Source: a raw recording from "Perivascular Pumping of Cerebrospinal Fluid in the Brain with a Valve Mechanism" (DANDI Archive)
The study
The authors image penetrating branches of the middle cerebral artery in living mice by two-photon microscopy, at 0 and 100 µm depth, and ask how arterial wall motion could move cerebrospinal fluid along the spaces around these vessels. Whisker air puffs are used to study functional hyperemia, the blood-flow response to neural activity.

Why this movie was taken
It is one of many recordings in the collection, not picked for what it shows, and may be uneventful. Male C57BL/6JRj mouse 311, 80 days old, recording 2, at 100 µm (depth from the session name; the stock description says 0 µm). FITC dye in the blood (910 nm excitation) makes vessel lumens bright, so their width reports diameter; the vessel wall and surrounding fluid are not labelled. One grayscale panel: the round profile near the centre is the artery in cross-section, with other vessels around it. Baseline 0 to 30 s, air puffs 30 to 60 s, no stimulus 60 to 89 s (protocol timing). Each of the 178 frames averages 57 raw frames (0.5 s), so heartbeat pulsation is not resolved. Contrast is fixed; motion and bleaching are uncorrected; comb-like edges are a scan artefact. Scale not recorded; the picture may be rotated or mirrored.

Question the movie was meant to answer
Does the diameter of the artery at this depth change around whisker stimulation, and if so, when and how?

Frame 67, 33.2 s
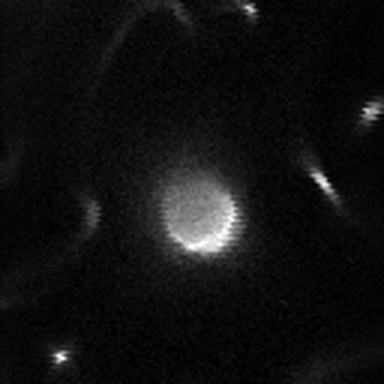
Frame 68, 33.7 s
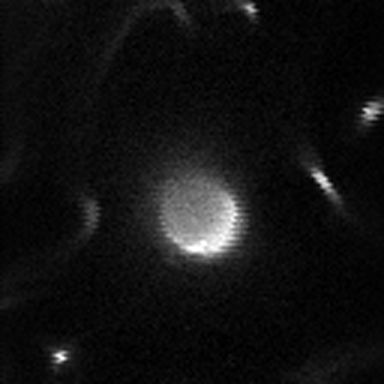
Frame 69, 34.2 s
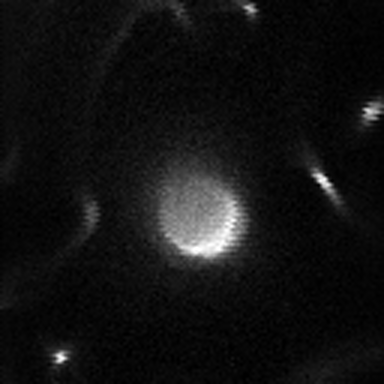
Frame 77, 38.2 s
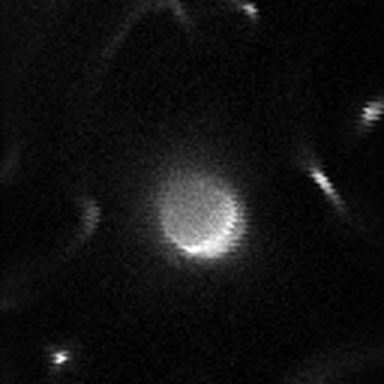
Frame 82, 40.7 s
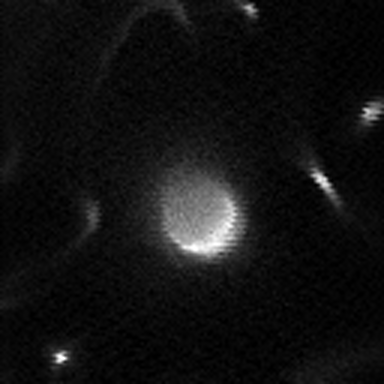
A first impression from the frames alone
Arteriolar dilation seems to push tissue several vessel radii away. Seen: the faint loop moves away from the vessel in each surge and returns in each sag, and the streak moves less in the opposite direction. In the contact sheets the compact vessel spot beyond the loop also appears to lie very slightly farther from the arteriole during the dilations, while vessels near the opposite border look fixed. Inference: the cortex may carry the displacement outward as a soft, nearly incompressible solid. The fall-off with distance would then show how much wall motion goes into tissue and how much is left to squeeze the perivascular space. The distant shift is close to the limit of what can be seen.

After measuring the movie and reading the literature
Tissue shifts outward around a widening brain artery
In one mouse, small vessels around a penetrating brain artery shifted slightly away from it when it widened during whisker stimulation and mostly moved back afterwards, but unevenly around the artery, and two other mice whose arteries widened did not show it.

What cannot be tested comes first. There is no depth stack, so axial motion is not excluded, and neither vessel wall nor perivascular fluid is labelled, so the movie cannot say how much wall motion enters tissue and how much squeezes the fluid space.

What is seen is solid. As the artery widened by 8 px on a fixed threshold, or up to 15 px at half height, 9 of 9 tracked neighbouring vessel features shifted outward in each of two surges, 7 of 9 by more than the largest null value; in null and late windows 0 of 9 did. The loop moved 2.7 px, the opposite streak 0.9 px and the spot 5.6 artery radii away 1.3 px. Two specks moved outward and returned, one less securely measured. Odd and even scan lines agree in 5 of 5 features, and neighbours' widths changed by at most 0.5 px in the first surge. Averaging 57 raw frames hides fast motion but should not make this pattern.

The cause is inferred. A shared drift fails while an outward field fits far better, so tissue pushed by the artery is preferred at about 65%. Depth motion stays a serious rival at about 28%: brightness of several features changes reversibly with dilation, and a comparison of two recordings, an imperfect depth surrogate, gave 5 of 6 features one radial sign, although the vectors did not match the surge.

Several results speak against a simple elastic solid. In the trough, with the artery still 3.6 px wider, only 4 of 9 features exceeded null and 3 of 9 pointed inward. Right and top features hardly moved. The fall-off exponent could be 0.65 to 5.9, so the proposed 1/distance law is unproven. Most important, only the same mouse repeats it: clearly in one further movie at the same field and weakly at the upper plane. In mouse 313 the features shared a leftward shift, and in mouse 309 nothing moved despite dilation. The count is 1 of 3 testable mice, and no claim is made beyond that mouse.

The kind of event is known. Kedarasetti and colleagues (PMC7441569, opened) measured outward tissue motion at 20-80% of wall motion around 21 arterioles, without delay. What is left is an unselected map around one artery, reaching several radii and uneven in direction. The source paper could not be opened, so it may already contain this.

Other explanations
1. Axial motion carrying tilted vessels sideways: about 28% as main cause, likely contributor. FOR: reversible brightness changes (above), speck amplitudes change too (surge 1: 0.89-1.25 for the three in the lower right); PMC7441569 reports vertical brain motion up to 5 um; mouse 313 shows large non-radial shifts. As an imperfect surrogate for a depth change I compared recordings 2 and 8: after removing a median offset, 5 of 6 features have the same radial sign, so a depth change might itself look partly radial; but the vectors do not match the surge (loop (0,9) against (-2.77,0.92); right radial -3.29 against surge +0.23), and the recordings may differ in more than depth. AGAINST: specks also shift; 9 of 9 outward.
2. Common drift: under 3% here (translation fails); it dominates mouse 313.
3. Halo of the widening artery: about 2%; background terms fitted, distant spot and specks move.
4. Neighbours changing calibre: about 2%. Now tested: widths of 5 of 5 features change by 0.5 px or less in surge 1 (loop 12.25 to 12.75, streak 8.75 unchanged, spot 10.5 to 10.0), too little for the loop, streak or spot shifts.
5. Noise, line-scan comb or averaging: rejected for the measured shift. Odd/even lines agree. Each frame is the mean of 57 raw frames, which blurs heartbeat and fast motion but should not create a reversible outward pattern (inference; raw frames were not available). Bicubic 3x enlargement: shifts are about 0.1-0.9 raw px; the injected-shift control was made after enlargement, so it does not test that step. Fixed contrast saturation affects the artery rim and hence diameter, not the dim neighbours.

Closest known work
Nearest: PMC7441569 (Kedarasetti 2020, opened). Two-photon imaging of 21 penetrating arterioles in 7 awake mice: tissue moves radially outward by 20-80% of wall motion with no delay; simulations plot displacement at several distances (Additional file 13 Fig S6c, by caption). Same: outward tissue motion during dilation, no lag, vertical motion as confounder. Differs: they correct motion, keep only outward well-correlated vectors and use one value per vessel for the average waveform. Left as new here: unselected vectors all around one artery, to about 5.6 lumen radii, uneven by direction; one mouse only.
PMC9107702 (passages opened): poroelastic simulation; no in vivo fall-off in passages read.
PMC9941497 (passages opened): endfoot tube dilates with the arteriole and perivascular space shrinks in REM sleep; wall-adjacent only.
PMC12927245 (passages opened): CO2 dilation and perivascular size; no distant displacement in passages read.
PMC12567072 (passages opened): endfoot valve model; used to identify the source.
PMC10509587 (source, could not be opened).

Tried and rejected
Common translation, constant and linear radial fields (fit worse than 1/r), but the exponent is too loose to confirm 1/r. Per-frame speck tracking (noisy). Surge-2 tracking of the lower speck failed (-5.57 px with negative amplitude) and was dropped from that fit. Fixed-threshold diameter in recording 8 showed almost no dilation; half-height showed about +8 px and was used. Possible new speck at (271,301) in surge 1 not above noise. Along-vessel shifts not used for streaks (aperture problem). Recording 2 versus 8 as a depth surrogate: inconclusive.

